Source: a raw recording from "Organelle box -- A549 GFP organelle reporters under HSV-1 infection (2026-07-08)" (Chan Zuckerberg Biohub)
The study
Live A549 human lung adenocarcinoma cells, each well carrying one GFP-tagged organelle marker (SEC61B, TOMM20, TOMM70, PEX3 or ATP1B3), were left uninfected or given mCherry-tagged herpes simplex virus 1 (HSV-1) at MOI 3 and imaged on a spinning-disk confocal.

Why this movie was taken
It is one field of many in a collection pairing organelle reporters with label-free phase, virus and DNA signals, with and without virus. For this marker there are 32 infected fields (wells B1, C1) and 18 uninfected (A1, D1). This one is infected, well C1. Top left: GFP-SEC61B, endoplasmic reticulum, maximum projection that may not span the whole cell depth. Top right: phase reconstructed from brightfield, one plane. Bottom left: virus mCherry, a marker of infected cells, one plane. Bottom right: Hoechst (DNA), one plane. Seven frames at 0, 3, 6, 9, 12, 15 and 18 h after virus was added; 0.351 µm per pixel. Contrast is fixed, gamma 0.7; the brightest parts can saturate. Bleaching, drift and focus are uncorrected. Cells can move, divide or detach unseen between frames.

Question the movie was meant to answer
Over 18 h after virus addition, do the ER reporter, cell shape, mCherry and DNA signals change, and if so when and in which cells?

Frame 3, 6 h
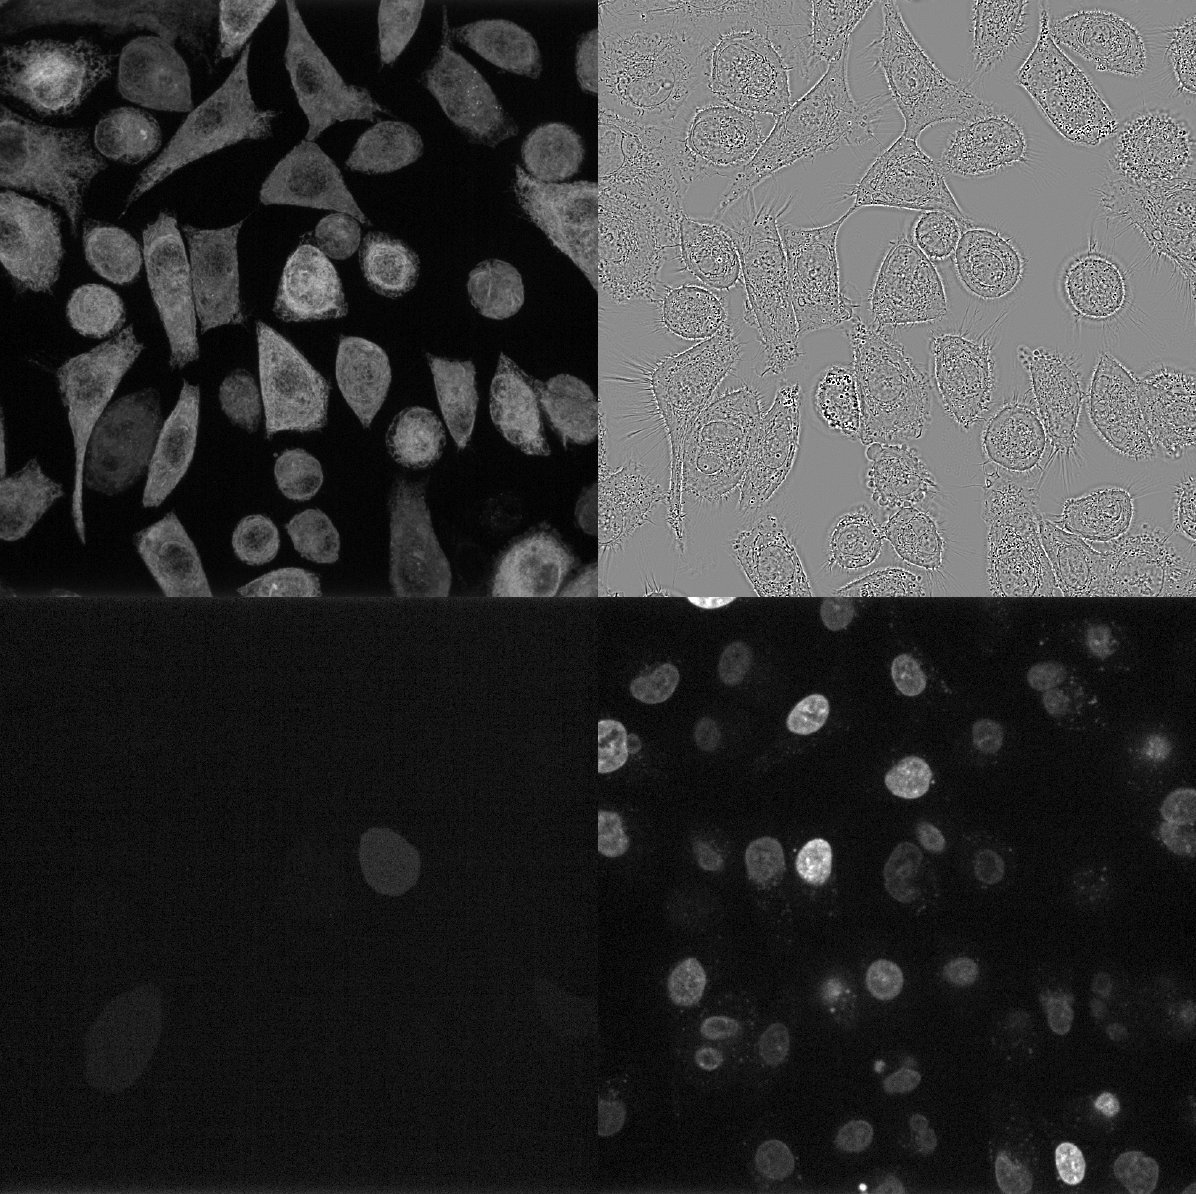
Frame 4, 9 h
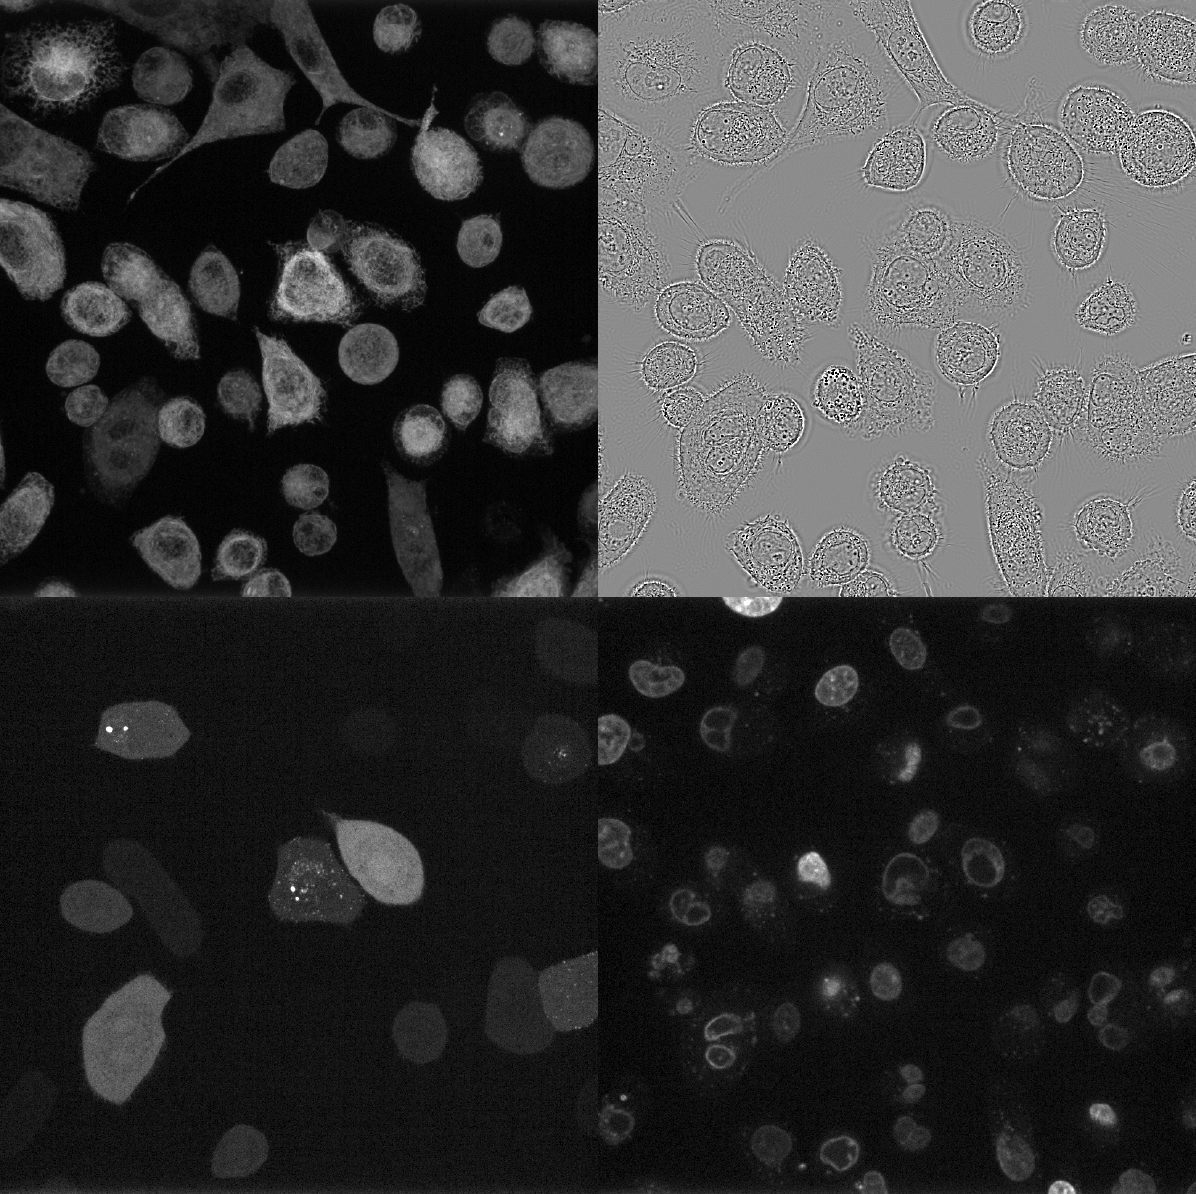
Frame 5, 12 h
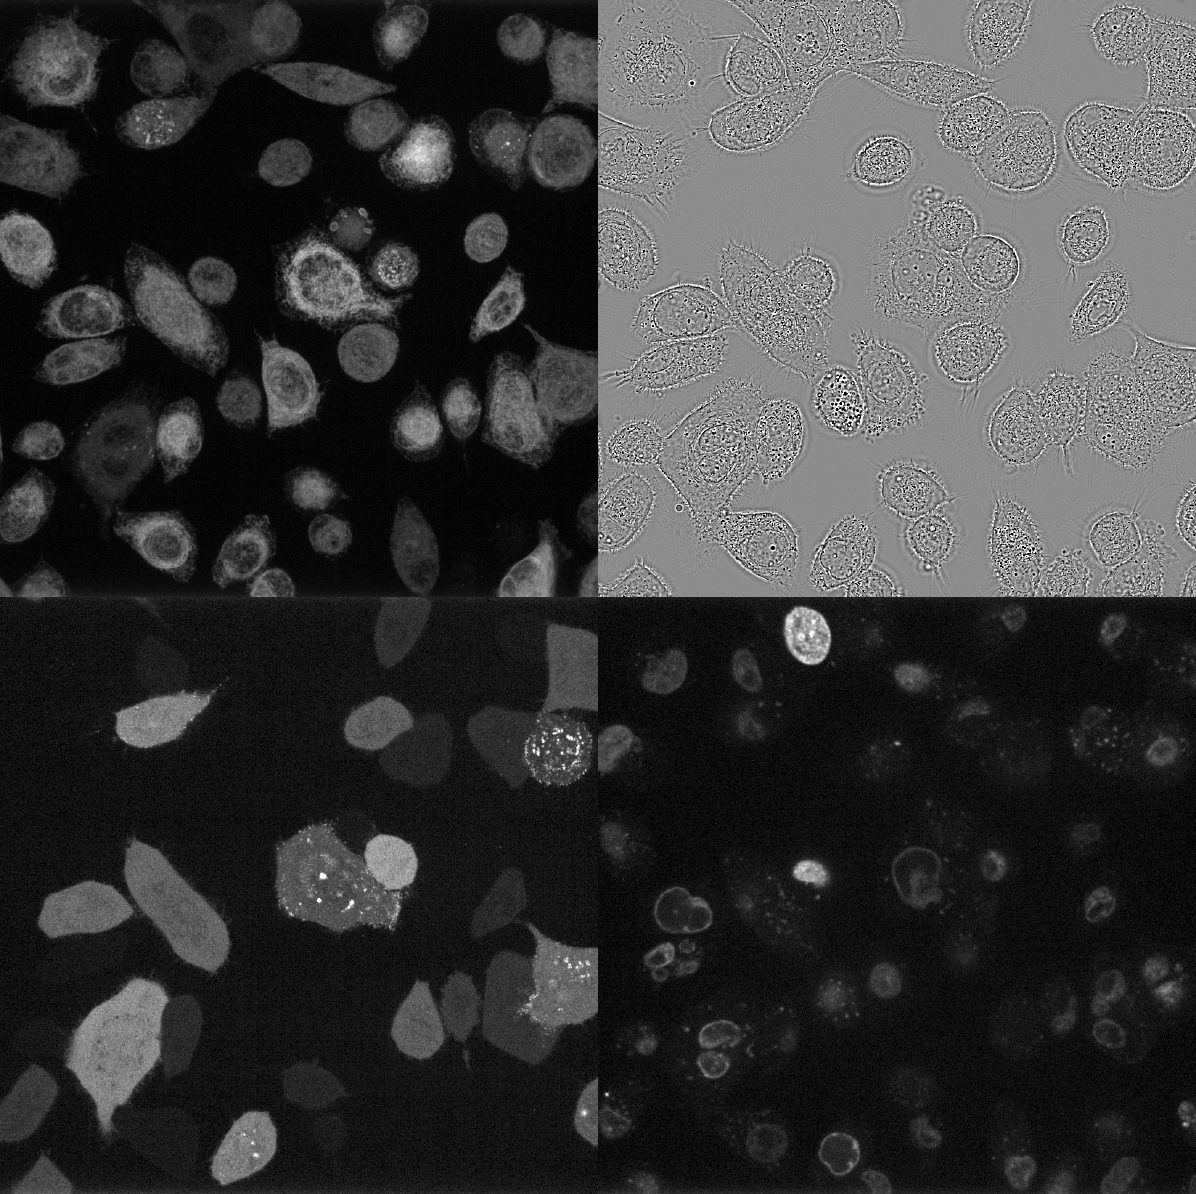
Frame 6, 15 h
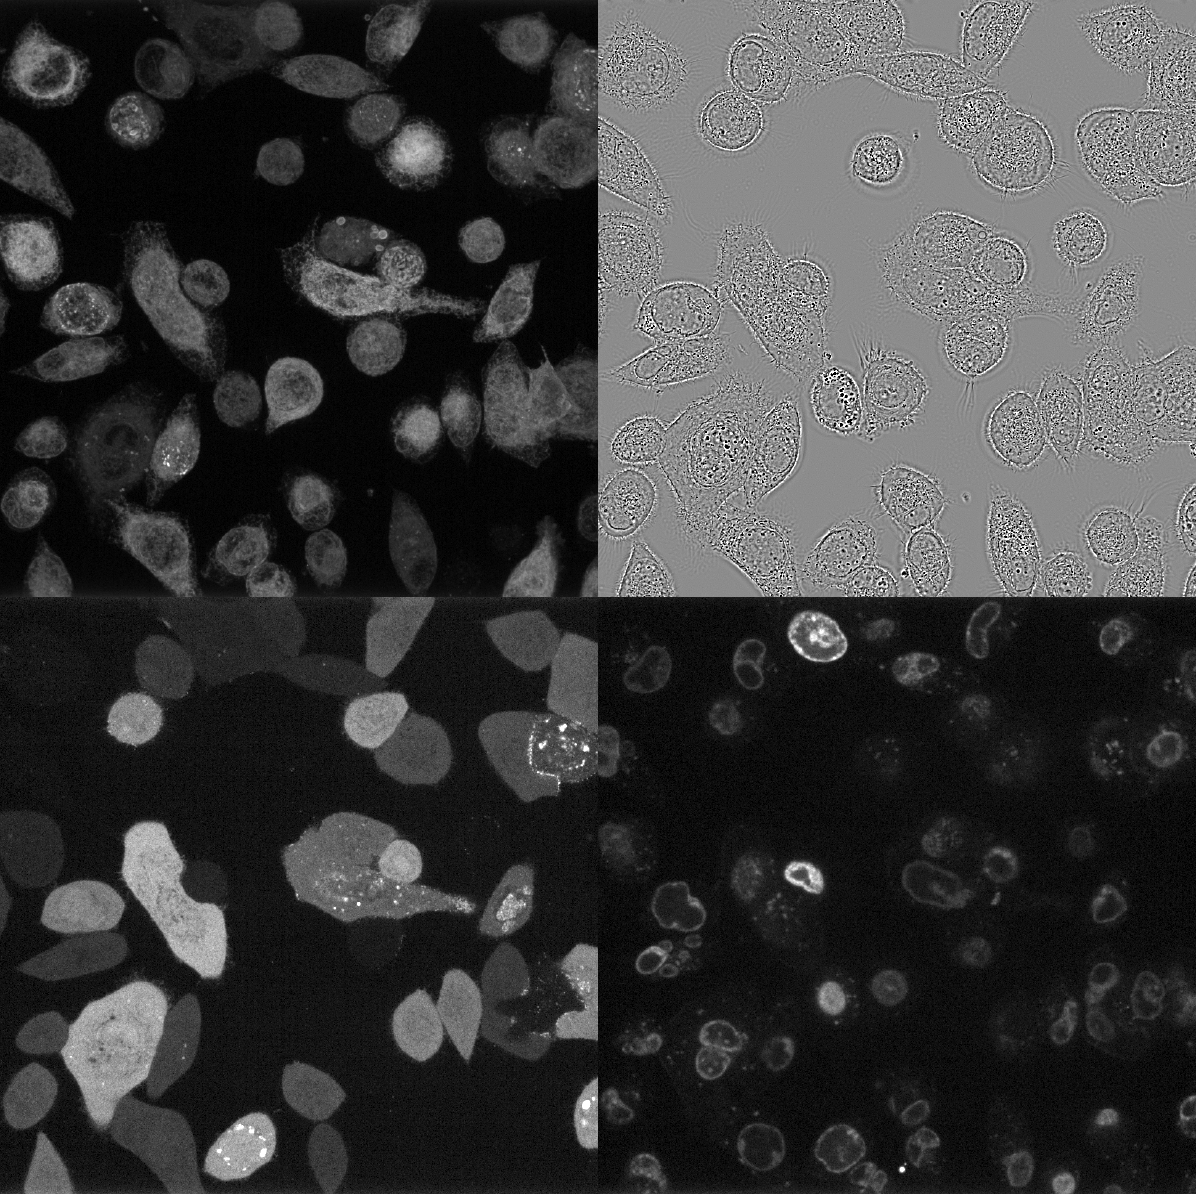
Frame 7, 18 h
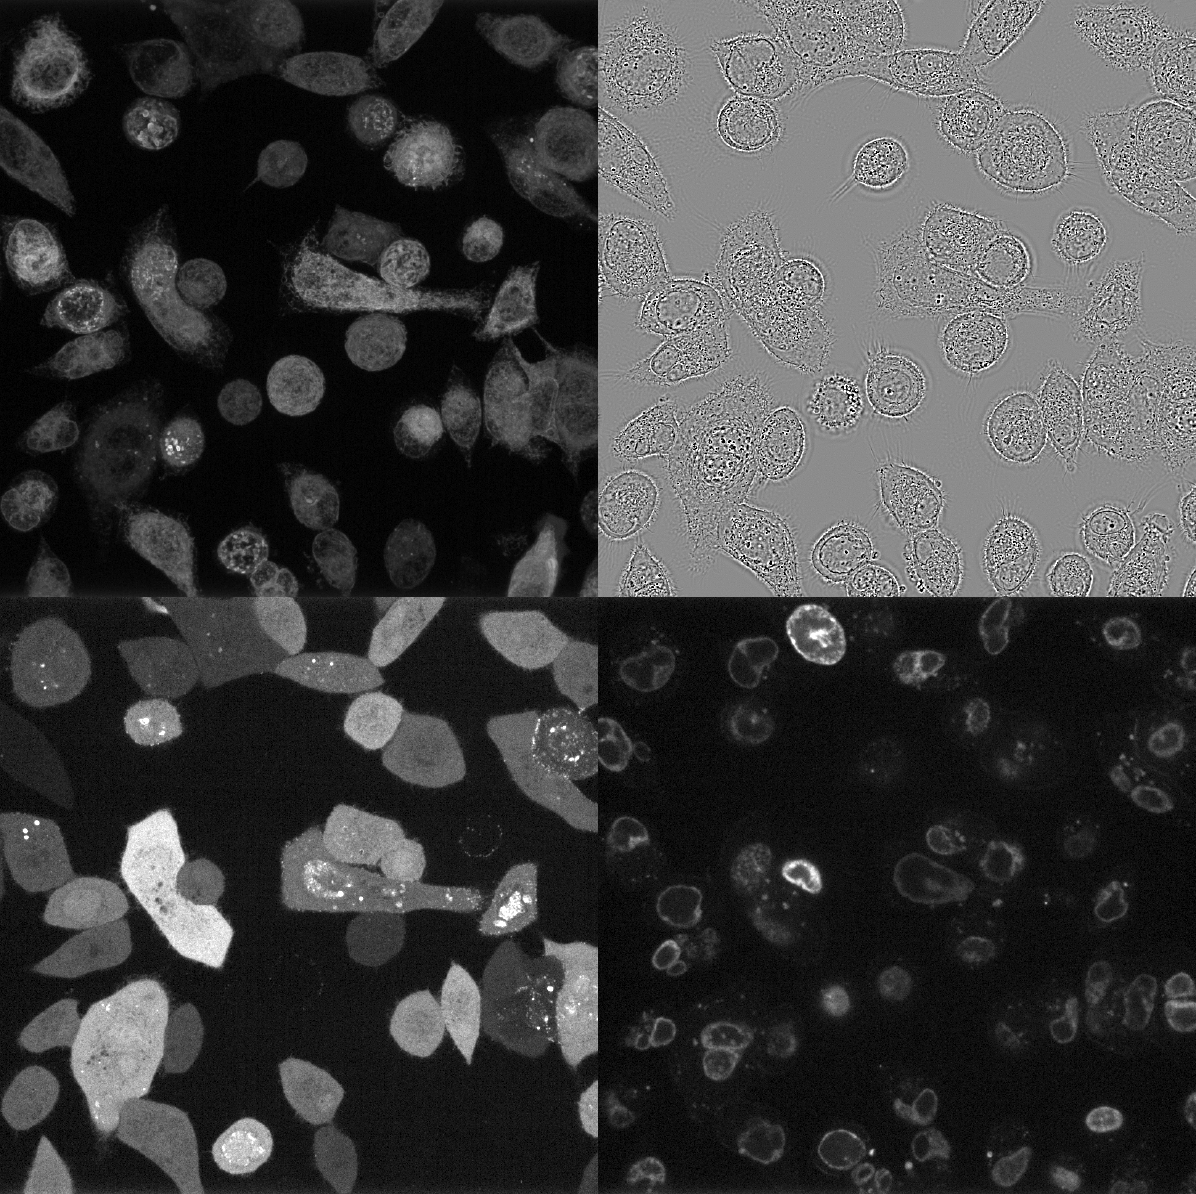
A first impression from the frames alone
Spread shape goes with strong viral expression, while the cells that stay negative are mostly round. Frames: many cells round by 6 h, before most show mCherry. From 9 h the strongest expressers include cells that are flat or elongated and put out tails, whereas at least five cells still negative at 18 h are mostly round. The usual expectation is that rounding marks advanced infection. Inference: early rounding and productive expression may be separate responses. Persistent rounding could mark an abortive or stress/antiviral state, while recovery of adhesion could permit expression or result from viral genes (HSV-1 US3 is known to alter cell shape and protrusions). The single mCherry plane may also miss signal in tall round cells.

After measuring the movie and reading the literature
Infected cells pull in before viral fluorescence appears
After herpes simplex virus is added, lung cancer cells pull in before most show viral fluorescence, the smaller ones tend to light up sooner, and cells grow in outline more often (34 of 53 against 23 of 70) in the 3-hour step in which they light up.

What could not be tested, or came out against the claim, first. There is no 3D mCherry, inactivated virus or mutant, and no single-cell shape control from confluent uninfected fields. With boundaries that ignore mCherry, the within-cell turn from shrinking to growing at onset is not significant (15 of 29 cells, p=0.22), and one infected field of four, B1_10, shows no growth at onset.

The first reader proposed that spread shape goes with strong viral expression while negative cells stay round, so early rounding and expression might be separate. The picture is partly there. At 12 h, 12 of 17 round cells are negative against 14 of 61 others (p=0.0008). It is absent at 9 h, weak at 18 h, and at 18 h round positive cells are brighter than the rest. The four strictly round negatives at 18 h are all in the main field; they may be late, uninfected, abortive or dying.

Two findings stand better. First, cells in 4 of 4 infected fields retract before most mCherry appears, and 2 of 2 uninfected fields instead fill in. Second, cells smaller at 6 h turn on earlier (59 tracks, within-field rho 0.39, p=0.004), although only one field is significant alone. This argues against early rounding being a sign of failed infection.

A third finding is tentative. Outlines grew in 34 of 53 steps in which mCherry appeared and in 23 of 70 steps in which cells stayed negative (p=0.0008 within field and interval). It is carried by the 6-12 h steps and by three fields. My earlier figures, 46 of 53 against 13 of 70, were inflated because the outline itself used mCherry. Final brightness is not predicted by 6 h size.

Could image handling produce this? GFP is a maximum projection with dim thin margins, phase and mCherry are single planes, and the movies are 8-bit with gamma. Thin edges can be missed and a rounded cell's footprint misjudged, so area is approximate. None of these would make infected fields retract while controls fill in. I opened 4 of 32 infected and 2 of 18 uninfected fields, from two wells each, and half the tracks are lost by 18 h.

Seen: retraction, timing and outline change. Untested: cause, order within 3 h, swelling against spreading, and any viral gene; US3 is only a candidate. The record reports no result. The nearest paper opened, PMC6249643, describes shrinkage and recovery for vaccinia. What is left as new is the HSV-1 timing, found in no paper opened here; older closed literature was not reachable.

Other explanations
1. Outline artefact: mCherry enlarges the mask. It did inflate the effect: 46/53 v 13/70 becomes 34/53 v 23/70, and the within-cell reversal loses significance. It does not remove the pooled difference (p=0.0008). About 25% for all of the onset step; it cannot explain the 6 h size result, since only a few cells have mCherry at 6 h.
2. Regression to the mean. Onset effect x1.33 after adjusting for starting area on GFP area, but that area lay inside mCherry-using outlines. About 15%.
3. One mCherry plane misses tall round cells. Against: round cells read up to 916 units; negatives equal background. Under 10%.
4. First reader: early rounding is separate from expression and persistent rounding is abortive or antiviral. Against: smaller cells at 6 h turn on earlier. Still possible for the 4 round negatives at 18 h, one of which was granular and compact by 6 h and may be dying. About 15%.
5. Retraction caused by something in the inoculum or a medium change rather than infection of each cell. Untested. About 15%.
6. Swelling, not spreading. Untested without volumes. About 20%.
7. Cell cycle or cell size sets both 6 h area and onset time. Untested; about 25% for the size-onset link.

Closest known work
Nearest: PMC6249643 (opened). Infected HeLa cells by holo-tomography; vaccinia-infected cells shrink and recover, and it cites rounding early and flattening late. Same: contraction then recovery. Differs: that part is vaccinia; for HSV-1 the passages seen report refractive index. Left as new: early retraction in HSV-1/A549 with smaller cells turning on sooner, and a tentative re-expansion at reporter onset.
- PMC7948757 (opened): HSV-1 dual reporter; rounding starts at stage 3 with late gC. Differs: here retraction precedes the reporter, whose promoter is unknown.
- PMC10374626 (opened): cell size uncorrelated with viral gene expression; one smaller, rounder HeLa group had higher expression. Agrees with no size relation at 18 h; fixed cells, no within-cell timing.
- PMC5676043 (opened): tracked cells; cell cycle, motility and density predict HSV-1 reporter onset. No retraction cycle in the passages read.
- PMC6570482 (opened): antiviral programme in rare abortively infected cells; precedent for rival 4, no shape result in the passages read.
- PMC13431605, PMC5086611 (opened): US3 alters actin and cell shape; possible mechanism only.
- PMC8310316 (opened): chromatin condensation and permeabilisation in plaques; different.
- PMC6070287 (not opened, abstract): translational shutoff then recovery during HSV spread; not a shape result.

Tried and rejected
- Outlines that use mCherry: circular. Results from them overstate the onset step and are replaced as headline by a check.
- Within-cell reversal at onset: significant in a check, not with mCherry-free boundaries; withdrawn as a claim.
- Isolated cells only: 13 steps, uninformative.
- Separate mCherry-independent segmentation and tracking: few tracks, same direction in all intervals, significant in one.
- Snapshot area-mCherry correlation: changes with time, absent among 18 h positives.
- 6 h roundness or area as predictor of 18 h mCherry: none.
- Single-cell area in uninfected fields: segmentation fails in confluent cells, so the control is field coverage only, and a matched single-cell null is missing.
- 3D integrated mCherry: not available; mean times area correlates with area by construction.

